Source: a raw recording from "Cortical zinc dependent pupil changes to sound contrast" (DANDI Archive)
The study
Awake head-fixed mice heard random-chord background sounds of equal mean level but low or high contrast (narrow or wide spread of sound levels) while auditory cortex was imaged and the pupil filmed. The authors ask whether contrast affects pupil diameter and whether synaptically released cortical zinc matters, using the zinc chelator ZX1, ACSF vehicle, or mice lacking the zinc transporter ZnT3.

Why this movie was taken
It is one vehicle-control trial of many, not chosen for what it shows. Male wild-type C57BL/6J mouse AA0320, 48 days old, after ACSF infusion into the cortex. Two-photon imaging of right auditory cortex, 5 frames/s, 0 to 33.8 s; viral GCaMP6f (CaMKII promoter, mainly excitatory neurons) brightens as calcium rises with firing. No sound 0-4 s; high contrast (40-70 dB) 4-14 s; low contrast (50-60 dB) 14-24 s; no sound afterwards. Left: fluorescence. Right: dF/F against each pixel's 25th percentile in the clip, -9.4% (black) to +98.5% (white); field-wide mottling can be depth shift. Motion-corrected, smoothed over three frames; scale not recorded; view may be rotated or mirrored. No pupil trace is given.

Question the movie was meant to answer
Does fluorescence in auditory cortex change during the trial, and if so where, when, and with any relation to sound onset, contrast switch or sound offset?

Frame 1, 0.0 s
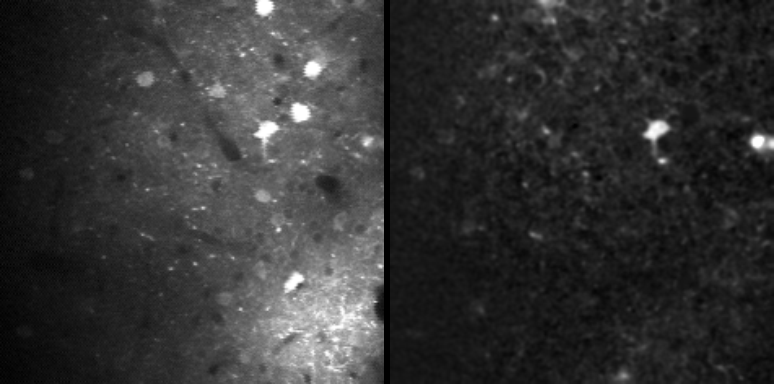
Excitatory neurons of auditory cortex, each carrying GCaMP6f, lie in a felt of dendrites and axons crossed by blood vessels, which show as unlabelled dark channels. Spikes open voltage-gated calcium channels, and the sensor brightens within a fraction of a second, then fades over roughly a second or less as calcium is pumped out; sustained firing keeps it bright. Sound input arrives through the thalamus and local circuits. In other work auditory cortical neurons adjust their gain to sound contrast (PMC6230796), as midbrain and thalamic neurons already do without the cortex (PMC6965083), and zinc co-released with glutamate raises the gain of sound responses in cortical principal neurons (PMC5876454). Here zinc is left intact, and the trial tests whether activity follows sound onset, the contrast switch or offset.

No sound is playing yet, but the cortex is not silent. One neuron is well above its own baseline in its soma, a thin process, probably a dendrite, and a small spot near that process's end; a second source near the tissue edge is also high. Both probably reflect spontaneous firing, or firing begun before the clip. Several other somata are bright in fluorescence yet near baseline in dF/F, so their brightness is steady: probably heavy expression or persistently high calcium rather than a current transient. The remaining neuropil shows only weak mottling, with no coordinated activation.

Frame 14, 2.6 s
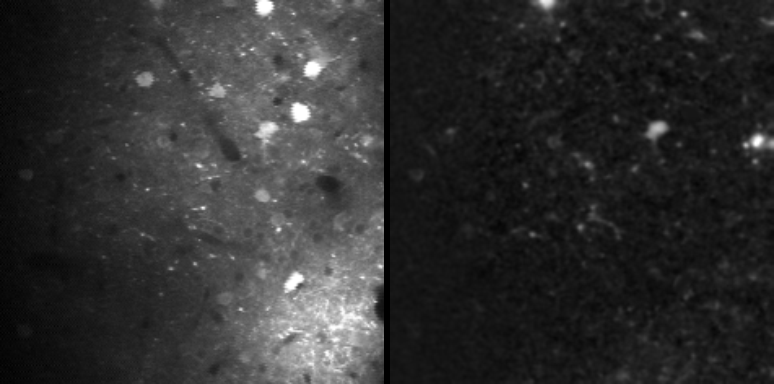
Still in silence, the active neuron is coming down from its calcium rise. Its process and the nearby spot fade almost to baseline by 2.6 s, while the soma dims but stays well above baseline. Thin processes have more membrane per volume, so they probably clear calcium faster than the soma. A decline lasting over two seconds is slow for GCaMP6f after a brief burst, so a large calcium load or some continued firing is likely.

Other elements take turns. A short neurite segment flares by 0.4-0.8 s and then decays, a source at the tissue edge strengthens by 1.8 s, and a thin curved neurite with small bright spots appears at 2.2-2.6 s. These are probably separate spontaneous events in axons or dendrites, although a small depth shift could also bring a fine process into focus. The other edge source stays high.

Beneath these the neuropil itself brightens by about 3% to a peak near 0.4 s, then falls by about 6% by 2.6 s, with no matching tissue shift. Other trials of this dataset show a similar early rise, so the start of imaging, perhaps its noise, may drive a weak shared response. The bright events ride on that slow decline, sparse and unsynchronised, and any sound response must stand out against both.

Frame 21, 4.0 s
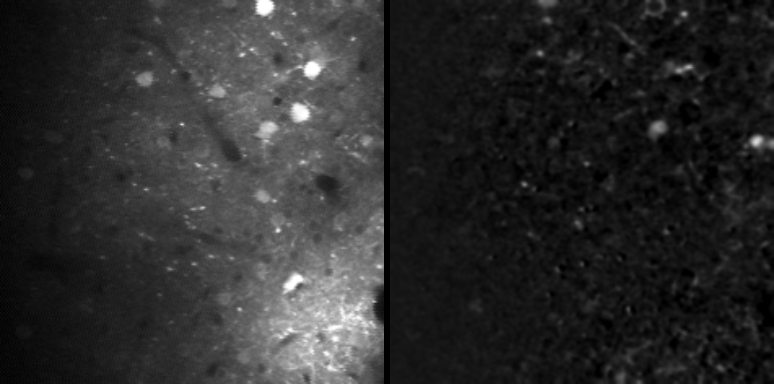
The spontaneous calcium events are winding down when, within one frame of sound onset, the tissue itself begins to shift. Between 2.6 and 3.8 s the active neuron's soma falls from about 56% to 39% above baseline, slow enough to suggest again a large calcium load or continued low-rate firing, and the part of its process nearest the soma stays faintly visible. The curved neurite fades by about 3.6 s, and the sources at both tissue edges decline.

At 3.8-4.0 s several unrelated thin processes appear together. By 4.0 s dark patches sit among them, and the small spots beside one edge source disappear while its main body persists. Firing alone would not explain these paired gains and losses; movement of the awake mouse, carrying neurites into and out of focus, probably does. The shift is slight at 3.8 s and jumps at 4.0 s, and temporal smoothing spreads any jump backwards, so whether it began just before or just after the first chord cannot be resolved. In other work sounds trigger small body movements in mice (PMC9905016, PMC13326863), so a sound-evoked twitch is possible. Either way it is not a neuronal onset response, and it obscures the frames in which one would appear.

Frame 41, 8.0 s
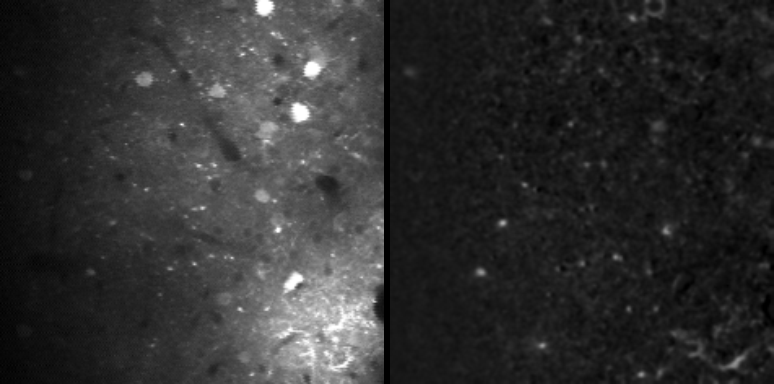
The first seconds of high-contrast sound bring no clear coordinated calcium response, but tissue movement hides part of the window. Paired bright and dark patches grow from 4.0 s, are strongest around 4.8-5.4 s and largely subside by 7.4 s. The neuropil therefore probably shifted out of plane and returned. The shift takes off within 0.2 s of onset, and smaller image changes occur at the same moment in two of five other trials of this dataset, so a twitch evoked by the first chords is a plausible cause. Neuropil fluorescence falls here by about 3% in the first second, whereas it rises by 2-6% at onset in four of those five trials, from other mice; movement could be masking a small rise.

The two long-active sources wind down. The neuron's soma fades gradually to about 13% above baseline, while the edge source, still near 60% at 5.2 s, declines steadily to about 13% by 7.0 s. Its firing probably stopped, although refocusing could contribute.

Small isolated elements take over in turn, one bright from 4.6 s and strongest around 5.4-6.0 s, another peaking near 7.4 s, a third by 8.0 s. These could be boutons, dendritic segments or small parts of cells. In the densely labelled region, connected branches emerge from 6.6 s and persist at 8.0 s, after the mottling eases, probably calcium entry into one neuron's arbor. This staggered timing looks more like ongoing activity than an onset response.

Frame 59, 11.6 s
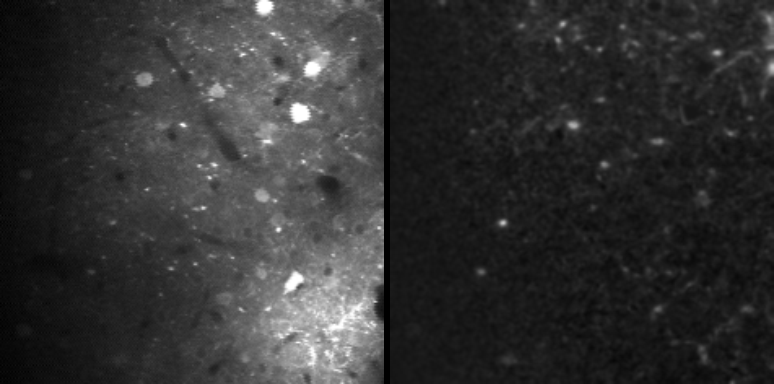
The cortex keeps producing scattered calcium signals through mid high-contrast sound, with no coordinated wave, while the imaged plane appears to drift slowly. From about 8.0 s a source at the upper tissue edge turns on; it is strongest at 9.2-10.2 s and still high at 11.6 s. This probably reflects sustained or repeated firing, but starting nearly four seconds after sound onset, it is not a prompt onset response.

The branches in the densely labelled region fade between 9.2 and 11.0 s, which fits one arbor clearing its calcium. Small spots come and go: a cluster near the upper edge peaks at 9.2 s, while two others rise by 9.8 s and persist.

One of these lies just beside a pale soma that fades from view over the same seconds, as a nearby vessel changes outline, so depth drift probably created part of that gain. From 11.2 s a second, larger source with a bright rim lights up at the edge beside the first. By 11.6 s a long thin neurite runs to this newcomer and a shorter one toward the first source. They may be dendrites filling with calcium, but thin processes appear elsewhere too, which favours refocusing.

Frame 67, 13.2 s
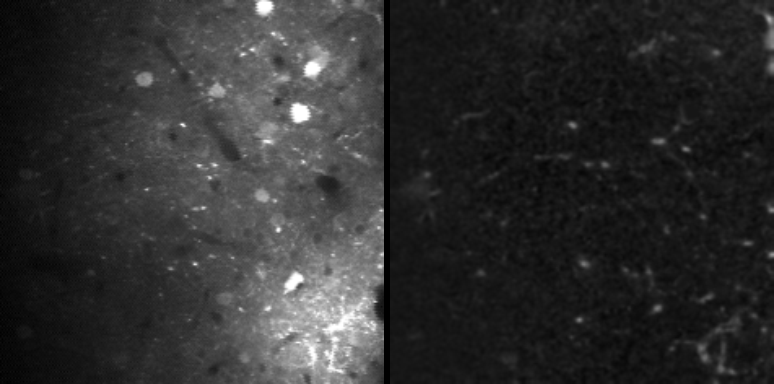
A second neuron at the upper tissue edge, beside the source that came on near 8 s, has its own calcium rise late in the high-contrast sound and then begins to clear it, while the imaged plane probably shifts again before the contrast switch. Its bright-rimmed body is brightest around 12.2 s. The long thin process running to it fades between 12.2 and 12.8 s, while the body is still raised and dims only partly by 13.2 s. That connection and order now favour a dendrite of this cell, draining calcium faster than its soma, over the refocusing I suggested at 11.6 s, though depth drift may contribute. The first source shows no matching rise: it declines from about 60% to 36% above baseline, so the two neighbours are not simply firing together.

From 13.0 s, thin segments appear across the field, including a faint patch with radiating processes in the weakly labelled region, while the large vessel's outline changes. Refocusing probably explains much of this. In the densely labelled region a new set of branches strengthens steadily from about 12.4 s, in a different pattern from those at 8.0 s, so another neuron's arbor is filling with calcium or coming into focus. Several small spots persist and others fade, without synchrony. All this precedes the 14 s switch, so it cannot be a response to it.

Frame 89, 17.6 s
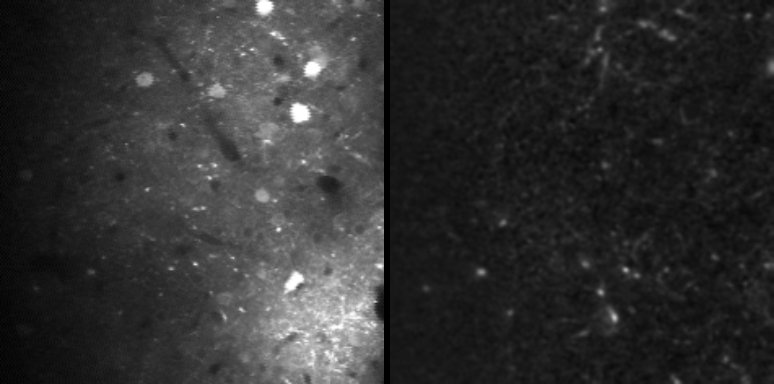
The switch to low contrast at 14 s brings no coordinated calcium response that I can separate from tissue movement. Mottling with dark patches strengthens around 14.6 s and eases by 15.4-16.2 s, so neurites probably shifted in depth. The switch could have prompted that movement, but similar episodes came earlier without one.

The two upper edge sources part company. The larger, later one fades by 15.4 s. The first, which had sunk to about 37% above baseline, brightens again to about 60% between 14.4 and 15.0 s, then declines from about 16.4 s. This is the closest single-cell rise to the switch, and renewed firing is possible, but it coincides with the mottling, so refocusing or chance could explain it.

The branches in the densely labelled region lose their dF/F signal between 14.0 and 15.4 s, but their outline then gives way to different texture by 16.2 s, so refocusing as well as calcium clearance probably removed them.

Small spots, probably boutons or dendritic segments, still peak at different times. By 17.6 s a branched process near the upper edge and a compact source bordering the dense region brighten, too late for a prompt switch response.

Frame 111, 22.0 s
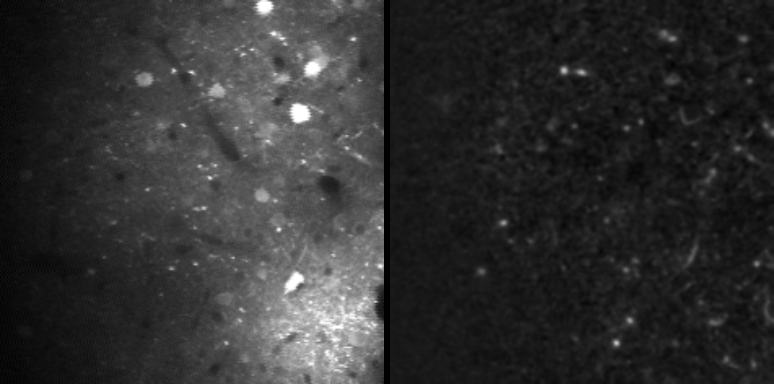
Well into low contrast, the cortex still produces local, staggered calcium events rather than a population response. The branched process near the upper edge is gone by 18.4 s, while the compact source bordering the dense region declines through 19.0 s and is lost by 19.8 s, probably calcium clearance helped by refocusing as mottling briefly rises.

The clearest event follows: two converging neurites near the tissue edge, beside the large vessel, appear at 19.0 s, peak together around 19.8 s and fade by 22.0 s. Because they peak as the mottling eases, calcium entry into branches of one neuron is more likely than movement alone. Edge branches in the dense region also brighten by 19.8 s but partly persist, so they need not share its source.

Paired spots in the weakly labelled region rise by 19.8 s, and another pair beside a vessel appears by 22.0 s; each pair could be boutons on one axon. The brightest somata stay near baseline, and nothing here is time-locked to the switch.

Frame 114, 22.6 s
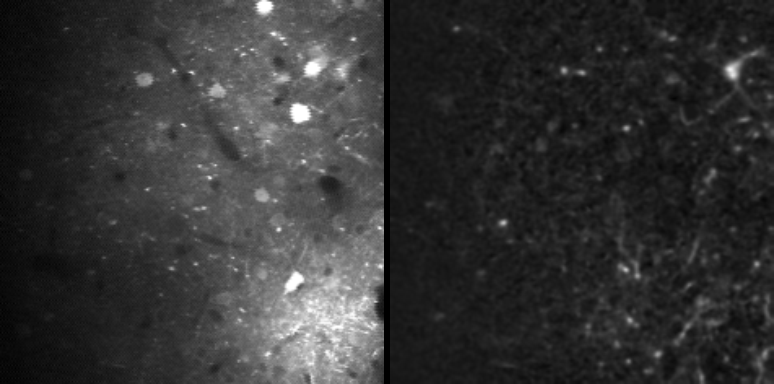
A neuron near the upper tissue edge, beside the brightest labelled somata, fires in late low contrast, giving the clearest whole-cell calcium rise since the contrast switch. Its soma is faint at 22.2 s, strong by 22.4 s and still brightening at 22.6 s, while one thick process and two thinner ones leaving its other side fill in with it. Soma and attached dendrites rising together within about half a second fit a burst of spikes that opens calcium channels throughout the cell. Three-frame smoothing blurs the true onset and any order between compartments.

Branches in and just outside the densely labelled region brighten from 22.4 s too, while several small spots elsewhere dim. The dense region's texture also changes in raw fluorescence, so refocusing probably explains part of this, though calcium entry there remains possible. The surrounding neuropil also brightens, by about 3% from 22.0 to 22.6 s, so the burst coincides with a weak, wider rise. Still, the neuron's labelled neighbours stay near baseline, and with over eight seconds since the switch and sound offset still to come, neither transition explains it.

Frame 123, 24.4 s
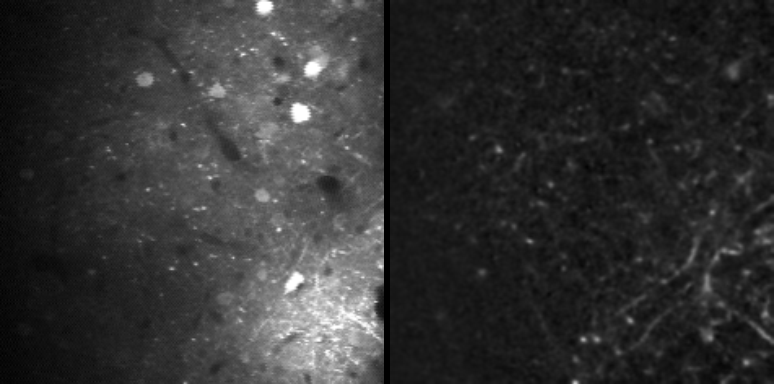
The neuron beside the brightest somata clears its calcium before the sound ends. Its soma peaks around 22.8 s, then declines to a faint patch by 24.4 s, while its thin dendrites are largely lost by 23.6 s. This decay fits one brief burst, with thin processes again emptying before the soma. A spot at the nearby tissue edge brightens by 23.2 s and fades by 24.4 s, so it may belong to another process or cell.

The larger change falls around sound offset at 24.0 s, in the dense region. A star-shaped source is already rising at 23.8 s, peaks at 24.0-24.2 s and then fades; its start is too close to offset, given the smoothing, to call a response. From 24.2 s a second neuron lights up with pyramidal form: a tapering soma, a process leaving its apex and two long basal branches, about 37% above baseline by 24.4 s. Its arbor becomes distinct in raw fluorescence while the nearby vessel, bright soma and much of the fibre texture hold their shape, so calcium entry is more likely than refocusing alone, although the tissue moves slightly at the same time. Beginning about 0.2-0.4 s after the sound stops, this cell is the best candidate offset response so far, but the general neuropil rises by less than 1%.

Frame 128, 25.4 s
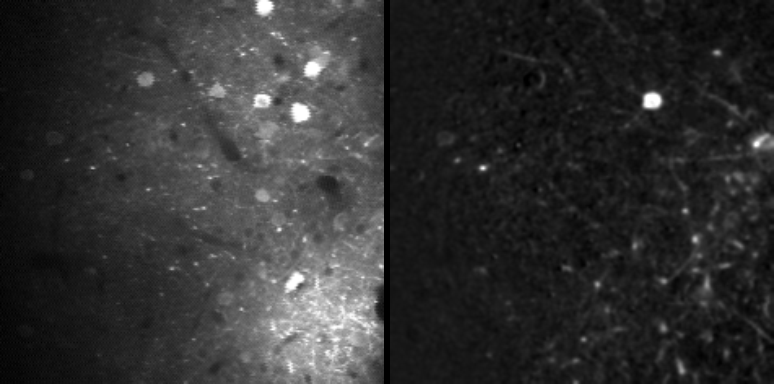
After sound offset, one neuron among the brightest somata starts a strong calcium rise. Barely visible at 24.4 s, it is a clear ring by 25.0 s and near the top of the dF/F range by 25.4 s. The ring fits GCaMP6f in cytoplasm around a nucleus that largely excludes it. Its labelled neighbours stay near baseline, so a spike burst in this cell is more likely than refocusing alone. Faint rings elsewhere and a thin process near a vessel also appear, however, so depth has probably changed.

A source at the nearby tissue edge joins by 25.2 s and strengthens sharply by 25.4 s, as thin processes running toward it brighten, probably its dendrites. The pyramidal cell in the dense region peaks at 24.6-24.8 s and then fades to about two-thirds of that by 25.4 s, probably through calcium clearance.

The two newer rises begin roughly 0.8-1.2 s after offset, allowing for smoothing. That is late for a prompt offset response, and one trial cannot separate a delayed response from spontaneous firing. The pyramidal cell, which began earlier, remains the closer match to offset.

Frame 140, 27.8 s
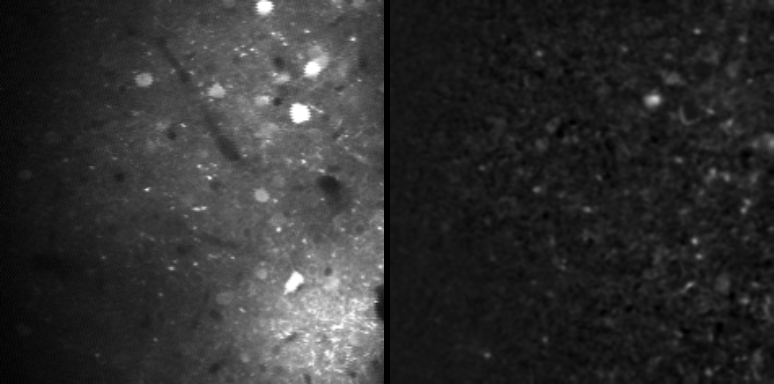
The two cells that became active about a second after sound offset are now clearing calcium, and no wider population response follows. The neuron among the bright somata declines steadily from 25.8 s but remains above baseline at 27.8 s, consistent with clearance after a strong spike burst. Its raw ring becomes a pale, uneven patch as a nearby soma comes into view, so depth drift probably exaggerates the fall.

The edge source stays active longer. A long process running to it is clearest at 26.2 s and nearly gone by 27.0 s, while the source itself dims mainly after 26.6 s. This again fits a dendrite emptying before its cell body, with refocusing possibly adding to the loss.

A curved neurite and spot near the upper vessel appear briefly around 26.6 s, and a bent segment beside the brightest somata persists from 27.0 s. The first may be a brief calcium event; the second, appearing with the drift, is more likely refocused. Nearly four seconds after offset, activity remains local and staggered.

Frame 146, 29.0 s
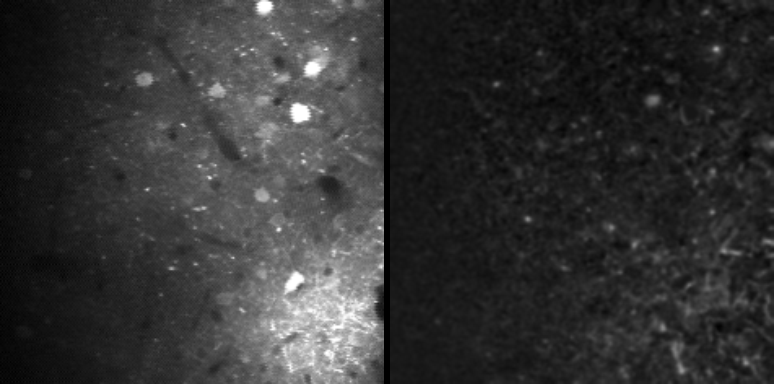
The neurites of the densely labelled region begin a late, patchy rise five seconds into silence, while one earlier active cell is still clearing calcium. The neuron among the bright somata is down to about 30% above baseline at 29.0 s, so its decline has lasted over three seconds. This suggests a large calcium load or some residual firing, with drift adding to the loss.

From 28.6 s, and most clearly at 28.8-29.0 s, short segments near the tissue edge and a diffuse haze with branches across the dense region brighten together. Calcium may be entering several neurites there. However, a pale soma in the same region loses its outline while new fibres sharpen in raw fluorescence, so a change of depth probably accounts for part of it. Neuropil across the field also begins to brighten, by about 2% between 28.6 and 29.0 s, so the rise is not confined to this region.

Elsewhere small spots, probably boutons or dendritic segments, take turns: one peaks around 28.6 s, a pair beside the dense region strengthens from then, and another near the upper edge appears by 28.8 s. None of this is time-locked to sound offset.

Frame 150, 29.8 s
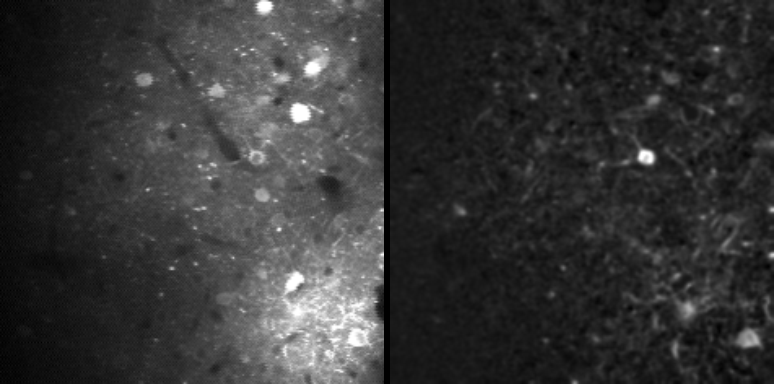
A neuron beside the end of the large vessel fires strongly, more than five seconds after sound offset. Its soma, not distinguishable at 29.2 s, is a clear ring at 29.4 s and near the top of the dF/F range by 29.6-29.8 s. Several attached processes light up with it, and one long thin branch is already fading at 29.8 s while the soma stays high. That pattern fits a spike burst loading the whole cell with calcium, then clearing fastest from thin dendrites.

Two sources in the dense region rise over nearly the same time: a star-shaped one with radiating branches from 29.2 s, and a triangular, pyramidal-like soma that strengthens through 29.8 s. Part of the haze I noted at 29.0 s was therefore probably this star-shaped cell's arbor filling. Both are probably firing, but faint rings and altered texture elsewhere suggest refocusing too. This is the tightest clustering of cell-sized signals so far, yet no sound transition is near, so shared spontaneous drive or movement is likelier than an offset response.

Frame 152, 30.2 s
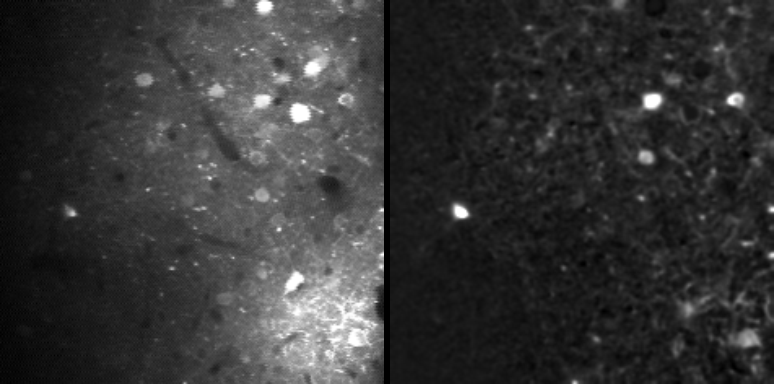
Three neurons, two of them newly active, fire almost together, so the cluster of activity in silence now spans widely separated parts of the cortex. The soma among the brightest labelled cells is the neuron that fired about a second after sound offset; still about 30% above baseline, it bursts again. A ring-shaped soma nearer the tissue edge and a lone compact cell in the weakly labelled region join it. All three are weak at 29.8 s, strong by 30.0 s and brighter still at 30.2 s. All three also brighten in raw fluorescence while most labelled neighbours stay steady, which favours spike-driven calcium entry. The large vessel's outline changes, though, so refocusing may add to it.

The neuron at the vessel's end is already clearing: its attached processes are nearly gone by 30.0 s, while its soma dims but stays raised. The star-shaped and triangular cells fade only slightly.

Neuropil across the field is also near its highest of the trial at 30.0 s, about 4% above its level at 28.6 s, with little tissue shift outside the active cells. This strengthens the idea of shared drive, perhaps an arousal-related shift in network state, though chance overlap remains possible. At about six seconds after sound offset, a direct offset response is unlikely.

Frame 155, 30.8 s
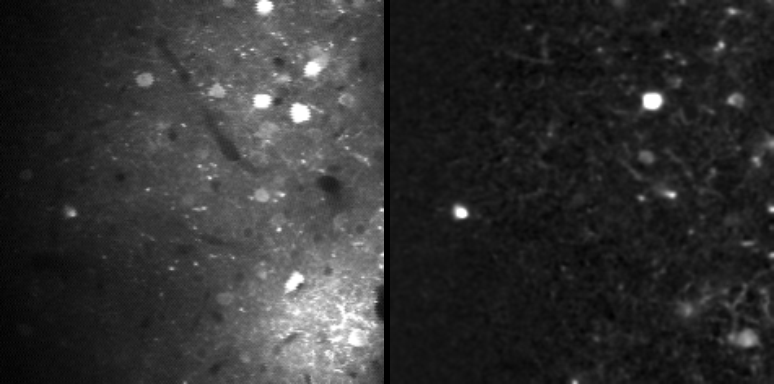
The near-synchronous cluster now comes apart, because its neurons clear calcium at different rates. The ring-shaped neuron near the tissue edge fades steadily from 30.2 s to a dim patch by 30.8 s, as expected after a brief burst, although its raw ring also loses definition, so a depth change may speed the loss. The lone cell in the weakly labelled region dims only slightly. The soma among the brightest cells instead strengthens until about 30.6 s and then holds, probably through continued firing or a larger calcium load; it sits at the top of the dF/F range, which hides its true peak. Any shared drive therefore did not give all three the same firing.

The vessel-end neuron keeps sinking, and the star-shaped cell loses its rays while its centre stays faintly raised. The triangular soma and nearby branches persist, though those branches change pattern, so refocusing probably contributes.

A small elongated source beside a pale, steady soma appears by 30.4 s and is strong from 30.6 s, probably a bouton or dendritic segment. No wider recruitment follows.

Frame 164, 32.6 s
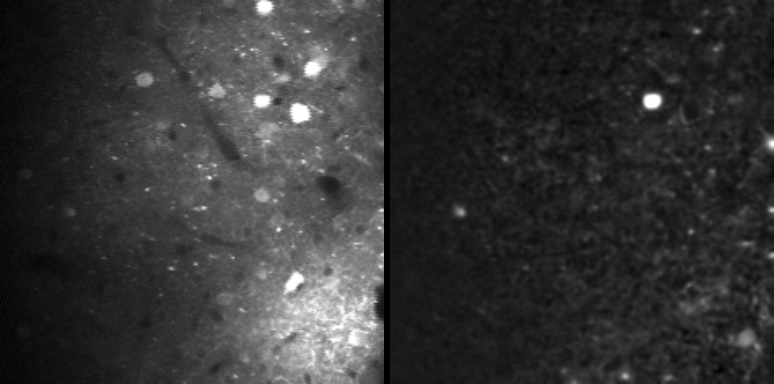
The neuron at the tissue edge, level with the vessel-end cell, fires again as most of the earlier cluster finishes clearing calcium. It is probably the cell that was active at 25-27 s, since the long straight process running inward at 31.2 s follows the same course as the one seen then. Already raised at 30.8 s, its body is bright by 31.2 s. The process fades by 31.6 s, when a second one is clearest; the second then fades by 32.4 s, while the body sags to about 60% above baseline and starts to recover. Draining dendrites on a still-loaded soma fit a spike burst, but the swap between processes suggests a depth shift too.

The lone cell in the weakly labelled region falls steadily to a dim patch, and the vessel-end and ring-shaped neurons sink to near baseline. The neuron among the brightest somata is clipped at the top of the dF/F range, but its dimmer rim dips by 31.2 s, recovers by 31.8 s and then falls by about a quarter by 32.6 s. That suggests one more burst followed by clearance, rather than constant firing, although focus could also change the rim.

In the dense region, the star-shaped cell gives way to patchy haze from 32.0 s as mottling spreads across the field, so refocusing probably dominates there. The triangular soma dims only slowly. More than eight seconds after offset, these events look spontaneous.

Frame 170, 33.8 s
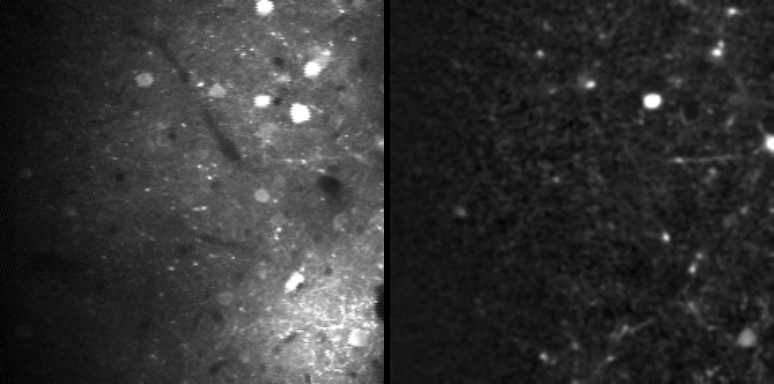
The tissue-edge neuron probably fires again as the trial ends. Its body climbs from about 70% above baseline at 32.6 s to the top of the range at 33.8 s, while the long process running inward from it returns and strengthens through 33.8 s, as expected when new spikes reload a dendrite that had emptied. The spot at the process's far end shows first, at 33.2 s, and the process also sharpens in raw fluorescence, so refocusing may contribute. The neuron among the brightest somata is still clipped at the top of the dF/F range; its rim stops falling after 33.0 s, so slow clearance of a large calcium load or some residual firing could both hold it there. The lone cell is down to about 20%.

From 33.4 s haze in the dense region gives way to distinct branches, probably mostly through a depth change. Small spots, probably boutons or dendritic segments, appear at staggered times.

Across this trial, large calcium rises stayed confined to single cells and neurites and were mostly unsynchronised. The tightest cluster came in silence, together with a weak neuropil rise, and no population response could be tied to onset, switch or offset.

